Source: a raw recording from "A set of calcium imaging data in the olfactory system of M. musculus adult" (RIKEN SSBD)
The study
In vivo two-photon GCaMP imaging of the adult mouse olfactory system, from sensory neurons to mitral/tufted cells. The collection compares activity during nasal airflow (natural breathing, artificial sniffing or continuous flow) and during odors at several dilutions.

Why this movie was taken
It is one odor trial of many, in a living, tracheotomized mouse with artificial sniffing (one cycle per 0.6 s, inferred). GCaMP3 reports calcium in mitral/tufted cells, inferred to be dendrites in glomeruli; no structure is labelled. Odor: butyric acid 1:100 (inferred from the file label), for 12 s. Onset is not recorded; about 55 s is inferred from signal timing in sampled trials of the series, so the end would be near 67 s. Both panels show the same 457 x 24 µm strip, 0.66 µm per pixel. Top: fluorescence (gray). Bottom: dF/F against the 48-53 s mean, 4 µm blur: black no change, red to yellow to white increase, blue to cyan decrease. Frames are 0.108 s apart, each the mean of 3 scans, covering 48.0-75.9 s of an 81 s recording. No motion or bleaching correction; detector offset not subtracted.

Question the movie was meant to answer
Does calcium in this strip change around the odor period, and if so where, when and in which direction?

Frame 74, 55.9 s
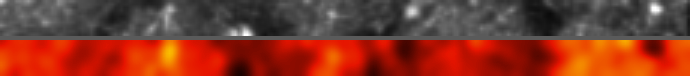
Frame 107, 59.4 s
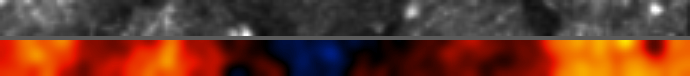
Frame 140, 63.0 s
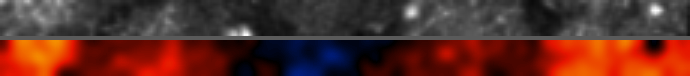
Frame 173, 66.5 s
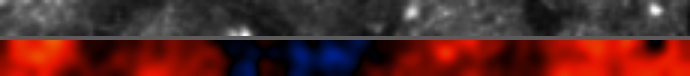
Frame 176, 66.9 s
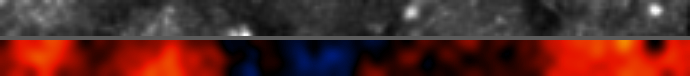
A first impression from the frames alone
The centre flips from excited to silent, and its airflow ripple does not return although the right end's does. Frames: the spot that brightens most near the centre at 55.9-56.0 s is close to the deepest part of the decrease from 57.5 s onward, so the same local neuropil appears to reverse sign. The pre-odor ripple of about 4% disappears and is still absent at 75.9 s, while the right end regains its ripple by about 69 s. Slow bleaching can lower a mean but cannot selectively abolish a rhythm. Inference: its sensory neurons may be in prolonged block or hyperpolarized by the odor, or local interneurons may hold it down. If it is a more extreme version of the neighbouring patch, it should rebound later, at still lower residual odor. Against this, it rose after the patch at onset.

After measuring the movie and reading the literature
Strong odor quiets one patch's airflow rhythm
In four of four trials in what is probably one mouse, a patch of olfactory-bulb tissue lights up for a sniff or two of butyric acid, then loses about 80-90% of its sniff-by-sniff rhythm until the movie ends about 8 seconds after the presumed odor end, while two nearby patches keep theirs; why is untested.

What cannot be tested comes first: nothing here images sensory axons, glutamate or interneurons, and all four movies share one odor, one dose and probably one mouse. The cause stays open.

What is seen is solid. Clean airflow makes the central zone, about 50 um wide, ripple once per sniff. On presumed odor arrival it flashes for one or two sniffs, dims slightly below its starting level, and loses most of its ripple. In 4 of 4 trials 10-12% remains during the odor and 13-20% at 69-75.95 s. Decoding the color panel gives the same fall, from 2.8-3.6% to 0.5-0.6%. A ripple of baseline size added to the late window is recovered. The right end never loses its ripple, and the patch rebounds to about five times its own baseline in the main movie. The centre's ripple is back before each odor, so the loss reverses.

Several measurements limit this. The ripple is not fully gone: the residual exceeds off-frequency noise in 4 of 4 trials, though its phase during odor matches the right end and it later correlates with the patch, as stray light would. It creeps up in the last 3 s in 4 of 4. The mean falls below the baseline troughs at 62-67 s in only 2 of 4 trials, and the right end also ends dim, so late dimming is weak evidence. The 'same spot' claim fails at fine scale. I correct my earlier statement that the reader's 4% was too low; the gray scale inflates percentages.

Averaging three scans cannot erase a 0.6 s ripple in one zone alone. The excerpt's missing last 5 s may hide recovery. In-plane shift is 0.7 um or less in main; depth was not tested, but selective, reversible loss of rhythm makes a pure artefact unlikely.

The low ripple persists while the set of active neighbours changes at odor end. This leans towards run-down of the zone's own input (about 45%) over inhibition in the bulb (about 32%). Against it, the centre rises 0.14-0.21 s after the patch in 4 of 4 trials, not expected of a more sensitive version of that patch.

The nearest opened paper, PMC8059884, shows biphasic responses with matching loss of glutamate. What is left as new is the lasting loss of the clean-air rhythm beside a rebounding zone, in one field. Iwata 2017, the likely source, could not be read and may plot it. Decisive tests: glutamate or axon imaging of this zone, lower dilutions, other odors, longer recordings.

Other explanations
1) Inhibition in the bulb, of output dendrites or sensory terminals, about 32%. For: strong neighbours, well-known circuits; fits the centre's later rise. Against: unchanged when the set of active neighbours changes. Not excluded: needs interneuron imaging or local receptor block.
2) Odor hyperpolarizes or blocks the receptor, about 10%. For: mean and rhythm both fall. Against: a burst of +49 to +137% (gray) at onset in 4 of 4, needing an added excitatory source.
3) Only the airflow response is suppressed, ongoing firing intact, about 8%. For: the fall in mean is small and below baseline troughs in only 2 of 4 trials at 62-67 s. Against: mean falls in all four.
4) Artefact alone, about 5%. Motion in main is 0.7 um or less and the centre keeps its pattern (r 0.93-0.96); ripple recovers between trials; injected ripple is recovered. Trial 19 shifts up to 2.4 um after 67 s, so its late values are weak.
   - Averaging/excerpt: 3-scan means at 0.108 s give 5-6 frames per cycle, too fine to erase a 0.6 s ripple, and would act equally on all zones. The excerpt omits the last 5 s and so can hide recovery.
   - Display: no centre pixel is clipped at black; the gray floor inflates percentages but not the loss ratio, which the panel repeats.
   - Focus change in depth was not tested (no calcium-insensitive marker).
5) Light spread from neighbours explains part of the residual: in odor its phase matches the right end (-14 to +9 deg); after odor it correlates with the patch at 0.25-0.38. Real remnant is not excluded.

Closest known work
Nearest opened: PMC8059884 (passages read). Glutamate and calcium imaged in the same glomeruli; biphasic excitation/suppression in 3.5% of glomerulus-odor pairs; suppressed output calcium nearly always goes with suppressed glutamate. Same: excitation then fall below baseline. Left as new: loss of the clean-air rhythm for about 8 s after presumed odor end, beside a rebounding zone.
Others, passages only:
- PMC8474650: output glomeruli with polarity change across presentations (18/500), on and off responses (28/500), off responses (2/500). Differs: no sniff ripple.
- PMC11908152: output glomeruli that rise then fall with concentration, explained by inhibition. Differs: across concentrations.
- PMC4585128: habituation for minutes after 30 s odor, attributed to the periphery. Differs: test pulses.
- PMC6597857: inhalation-linked suppression in mitral/tufted cells. Differs: slow inhalations.
- PMC7378796: sniff-locked calcium without odor. Differs: no prolonged loss in passages read.
- PMC13116878: airflow drives basal glomerular activity.
- PMC7335155: antagonism in odor mixtures.
- PMC6397952: ON/OFF-like concentration-change cells.
Not open: PMC6666444 (Lecoq 2009) and PMC3098702 (Ghatpande & Reisert 2011); leads only, and the first, on peripheral adaptation at high odor concentration, may come nearer.

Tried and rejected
- Same spot reverses: rejected at fine scale in main (r 0.18) and trial 16 (0.21); trials 20 and 19 give +0.54 and +0.63, the opposite of what it predicts.
- Ripple wholly abolished: rejected; residual above the off-frequency 95th percentile in 4 of 4.
- 'Reader's 4% is too small' (my first report): withdrawn, panel decoding gives 2.8-3.6%.
- 'Settles below its baseline troughs' as a general result (my first report): narrowed to 2 of 4 trials at 62-67 s, 3 of 4 after 70 s.
- Frequency shift: rejected, right end stays at 1.66-1.67 Hz.
- In-plane motion and noise as cause of the loss: rejected in main; depth change untested.
- Later rebound: not testable, movie ends at 75.9 s.

